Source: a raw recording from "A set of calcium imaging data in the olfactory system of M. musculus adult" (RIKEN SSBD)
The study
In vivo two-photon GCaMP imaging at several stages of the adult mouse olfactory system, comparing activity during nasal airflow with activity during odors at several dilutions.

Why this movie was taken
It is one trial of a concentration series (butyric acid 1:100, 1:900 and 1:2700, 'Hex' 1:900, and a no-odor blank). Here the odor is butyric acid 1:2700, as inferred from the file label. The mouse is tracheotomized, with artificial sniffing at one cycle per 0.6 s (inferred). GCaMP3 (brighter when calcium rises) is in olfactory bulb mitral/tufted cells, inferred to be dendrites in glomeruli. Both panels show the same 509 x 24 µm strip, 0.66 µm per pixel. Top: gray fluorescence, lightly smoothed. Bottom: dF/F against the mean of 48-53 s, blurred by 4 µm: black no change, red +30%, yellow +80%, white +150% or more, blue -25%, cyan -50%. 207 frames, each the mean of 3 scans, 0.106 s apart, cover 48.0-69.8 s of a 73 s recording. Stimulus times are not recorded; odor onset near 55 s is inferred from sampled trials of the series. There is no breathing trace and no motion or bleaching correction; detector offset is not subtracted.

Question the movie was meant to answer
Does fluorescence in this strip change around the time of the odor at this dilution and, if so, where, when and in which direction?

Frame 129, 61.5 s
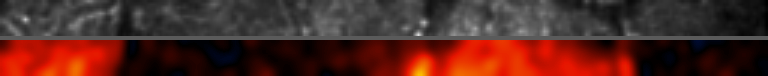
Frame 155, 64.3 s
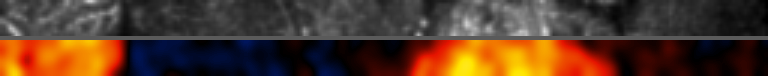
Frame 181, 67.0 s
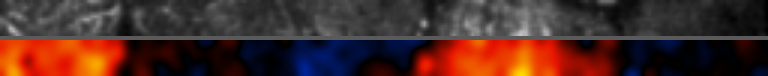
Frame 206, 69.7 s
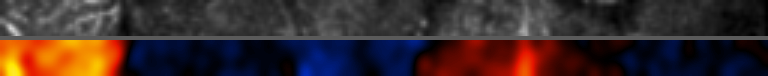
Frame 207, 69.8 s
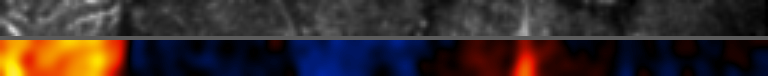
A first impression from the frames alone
When the sniff rhythm breaks, one glomerular territory collapses while another rebounds. Seen: after 69.2 s the compartment past the gap falls from about 64% to 11% over baseline, below every trough since onset, and misses its next peak. The fine-process dendrites meanwhile rise to about 58%, above their recent 38-42% peaks. The middle territory sinks a further few percent. Known: clean-air inhalation suppresses some mitral/tufted cells. Inference: a failed or late sniff may have removed excitatory drive from one territory and a sniff-locked brake from the other. If so, the after-response would be airflow-maintained in one and airflow-suppressed in the other, instead of both passively sensing lingering odor. A state change in the bulb or withdrawn lateral inhibition are alternatives.

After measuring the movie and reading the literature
When sniffing seems to stop, two after-responses diverge
In one trial in one mouse, the 0.6 s sniff rhythm in the olfactory bulb seems to stop about 9 s after a butyric acid odor ended, and in the same video frame one lingering response starts to collapse while another starts to climb; the airflow itself was not recorded.

No airflow was recorded and the clip ends 3.2 s before the recording, so why this happened is untested. It is one event, in 1 of 5 trials, in one mouse.

In this tracheotomized mouse, territories of the olfactory bulb brighten and dim with a 0.60 s sniff rhythm. Butyric acid 1:2700 strongly drives two, fine processes at the left and a broad territory past the central gap, and both stay bright after odor ends near 61 s.

The event is seen. From frame 205 (69.6 s) the past-gap territory falls to 7.3%, below every earlier value since onset (lowest 21.1%), while the fine compartment rises to 57.9%. 'Rebound' needs narrowing: that level exceeds its last four peaks but not those of 62-66 s (up to 59.9%). The unbroken rise of 33.9 points is what stands out; 13 earlier rises reached at most 18.1. Forecasts of the rhythm miss by -26 and +20, outside 248 overlapping controls; the middle, mid1 and right regions stay inside theirs. Opposite signs and stable position argue against motion or gain.

Loss of a sniff is the likeliest trigger (about 80%), since both territories depart in the frame when the next cycle was due. A planned stop about 15 s after odor onset is plausible. The other clips end just too early to test it.

Other trials do show how the fine compartment relates to sniffing. Before and during odor it moves broadly with the middle territory. After butyric acid it is antiphase in 26 of 27 cycles over 3 of 3 trials, against 0 of 18 after blank and Hex; 12 of 12 sub-areas agree in each butyric trial, and both panels give the same shift. On the absolute clock the shift is 124-139 degrees, so a delay near 0.25 s fits as well as a sign change. Only the final rise, once, favours sniffs lowering the signal over a delay. Large phase shifts also occur in the past-gap territory, in three other trials, so the shift is not unique to one compartment, and past-gap's need for sniffing rests on this trial alone.

If sniffs do lower the fine signal, inhibition and washout of residual odor fit equally. The reader's contrast between airflow control and lingering odor is therefore not established.

Nearest opened paper: PMC6597857, where clean-air inhalation suppresses some mitral/tufted cells. Possibly new are the odor-specific phase shift of an after-response and the opposite fates at an apparent sniff stop. The probable source, Iwata 2017, could not be read. Decisive tests: the raw file to 73 s, pump timing, repeated stops, and receptor-terminal imaging.

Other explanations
Trigger of the event:
1. Sniff stop or missed sniff, about 80%.
2. Bulb state change with normal sniffs, about 15%. For: the fine level had drifted over several seconds and its end value lies within its 62-66 s range. Against: same-frame departure at cycle time. Only a flow trace can exclude it.
3. z-motion or file-end artefact, about 5%. For: mid-strip correlation slightly low at 206-207, though activity itself changes there. Against: opposite signs, no lateral shift, stable structure elsewhere.

Why the fine signal falls once per sniff and climbs at the end (all untested):
A. Washout, about 40%: clean air dilutes residual odor, which builds up without flow. For: seen only after butyric acid, the odor that drives this compartment. Must be glomerulus-specific.
B. Sniff-locked inhibition, about 35%. For: clean-air inhalation can suppress mitral/tufted calcium. Lateral inhibition from past-gap as the general cause is unlikely: the same shift occurs in Bua100, where past-gap has almost no after-response.
C. Delayed excitation, about 25%. For: the shift is not exactly 180 deg. Against: the uninterrupted final rise, one event.

Past-gap: 'airflow-maintained' rests on this trial. In Bua900 its weaker after-response was -95 then -33 deg from middle, not the -12 and -3 deg seen here.

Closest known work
Nearest, opened: PMC6597857 (passages read). Same: two-photon calcium imaging of mitral/tufted cells with artificial inhalation; clean-air inhalation phasically suppresses some cells; small transients after odor are put down to incomplete clearance. Differs: 0.25 Hz inhalations; the passages read show no compartment whose sniff phase shifts after odor, and no sniff stop. Left as possibly new: the butyric-specific phase shift of an after-response (3 of 3 trials, one compartment) and opposite fates at one apparent stop.

Other papers, passages read:
- PMC13066794: glomerular OFF responses lasting seconds; no controlled sniff phase in the passages read.
- PMC8059884: inhalation can lower glomerular glutamate, attributed to clean air; some responses outlast odor. Input imaging.
- PMC7378796: inhalation-linked hyperpolarization of putative tufted cells; no after-response.
- PMC13116878: nostril plugging lowers basal glomerular activity; 40-80 min scale.
- PMC3610170: changes in sniffing at odor offset can look like responses.
- PMC3027679 (one passage): airflow entrains rat mitral/tufted cells.

Not opened: PMC5179112 (abstract), respiration-linked excitation then inhibition.

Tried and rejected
Measurements against the reading:
- Fine end value is within its 62-66 s peaks.
- Middle, mid1 and right are within the forecast control range. Mid1's z -3.9 at frame 207 also occurs in Hex without an event.
- Phase shift is not exactly 180 deg.
- Large base-to-after phase shifts are not unique to fine: past-gap shifts by -128 (Bua900), +153 (Bua100) and -168 deg (Hex), some at very small amplitude. Past-gap also differs between trials before odor, so it is not used as a second case.
- Bua900 past-gap is slightly low in its last frame (z -2.1): too weak to count as a repeat.

Data processing: each frame averages 3 scans, 5.7 samples per sniff, enough to order the phases of a 0.6 s rhythm. The 48-53 s baseline and unsubtracted offset change sizes, not signs; blur softens borders. Gray panel agrees with dF/F. Fine is clipped at white for 12-18% of pixel-frames during odor, none after, so odor-period amplitudes are lower bounds. The excerpt cannot create the event but cuts it at 0.3 s and hides its outcome and its repeats.

